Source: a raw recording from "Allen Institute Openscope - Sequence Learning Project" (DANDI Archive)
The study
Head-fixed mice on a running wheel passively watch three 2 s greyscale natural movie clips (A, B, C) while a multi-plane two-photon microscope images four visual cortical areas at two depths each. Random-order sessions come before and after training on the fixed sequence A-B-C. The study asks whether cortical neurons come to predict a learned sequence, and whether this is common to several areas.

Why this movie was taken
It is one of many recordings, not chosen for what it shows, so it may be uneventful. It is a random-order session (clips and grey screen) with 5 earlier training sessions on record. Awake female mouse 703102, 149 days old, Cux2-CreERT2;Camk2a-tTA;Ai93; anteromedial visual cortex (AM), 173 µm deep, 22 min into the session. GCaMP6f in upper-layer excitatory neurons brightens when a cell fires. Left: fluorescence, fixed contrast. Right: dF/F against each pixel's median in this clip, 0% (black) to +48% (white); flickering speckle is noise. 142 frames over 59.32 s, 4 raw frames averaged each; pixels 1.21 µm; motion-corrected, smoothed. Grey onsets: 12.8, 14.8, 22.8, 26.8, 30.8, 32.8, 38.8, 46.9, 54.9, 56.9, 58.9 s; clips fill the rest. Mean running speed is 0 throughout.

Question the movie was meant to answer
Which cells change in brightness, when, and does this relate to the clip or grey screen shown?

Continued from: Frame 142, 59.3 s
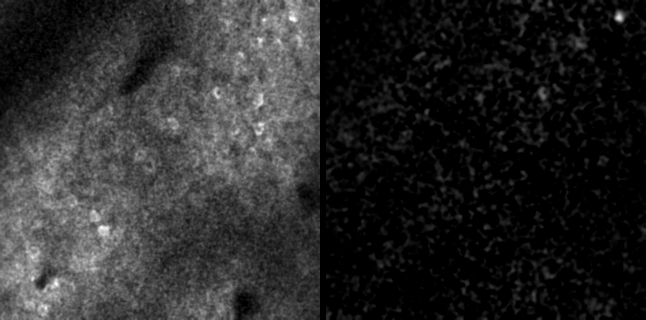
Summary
Layer 2/3 excitatory neurons in AM fire sparsely: spikes admit calcium, GCaMP6f brightens, and the signal fades as calcium is cleared, usually within a second. Here single neurons or small groups fired in turn, and many returned at a fixed moment of one clip. During A, a pyramid-shaped soma tended to fire near 0.7 s, one member of a close pair near 1.0 s (with lit dendrites at 10.1, 21.9 and 50.1 s), a mid-left soma near 1.5 s and a vessel-side soma near 1.8 s. During B, one ring-rich-region neuron fired within about 0.4 s, others at 0.5 to 1 s, and a mid-field neuron at 1.6 to 1.8 s. During C, a lower-vessel soma fired near 0.7 s and an upper-vessel one near 1.6 s. Strength varied between repeats. Other neurons fired in grey (16.4, 27.8, 31.6, 40.4, 56.4, 58.5-58.9 s). Resting rings and vessels kept their pattern throughout, so most flashes are firing, although small depth changes cannot be excluded.

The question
Yes, for a subset of cells. Of 62 active spots, some possibly parts of one cell, about 20 differed with the item shown at P < 0.01 when item labels were shuffled, against fewer than one expected by chance; all preferred a clip, none grey. The mid-field neuron fired in all six showings of B and began no burst in A, C or grey. The pair neuron rose in all eight showings of A, seven times clearly. The lower-vessel soma fired in five of six showings of C. In a recording of the same field one day earlier, eight of ten such neurons found again preferred the same clip and phase. Grey began after a clip seven times with no consistent response. Other cells, such as the narrow profile at 16.4, 19.8 and 23.6 s, showed no relation to the screen. Movie-selective firing is common in AM and its neighbour PM (PMC10619982).

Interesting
1. The mid-field neuron fired late in B whether B, A, C or grey came next, and not late in A or C. It therefore seems to follow late content of B rather than anticipate the next item. Confidence is high for the locking, moderate for the cause. Whether training changed it needs the same cell in sessions before training.

2. Close neighbours behave independently: one of a pair follows A while its bright partner never follows the clips. They may receive different inputs, or the partner may have high indicator expression or altered calcium handling. I am sure of the difference, not its cause. Session-long tuning, with a structural marker for expression, would help.

3. Neurons burst in grey (56.4, 58.5-58.9 s) while the wheel was still, and one at 56.4 s was the cell that marks the beginning of B. Internal state, such as arousal, small movements or replay of movie activity, could drive this. Confidence is moderate for firing, low for cause. Pupil and face video, and a test of whether clip-locked cells fire in order during grey, would help.

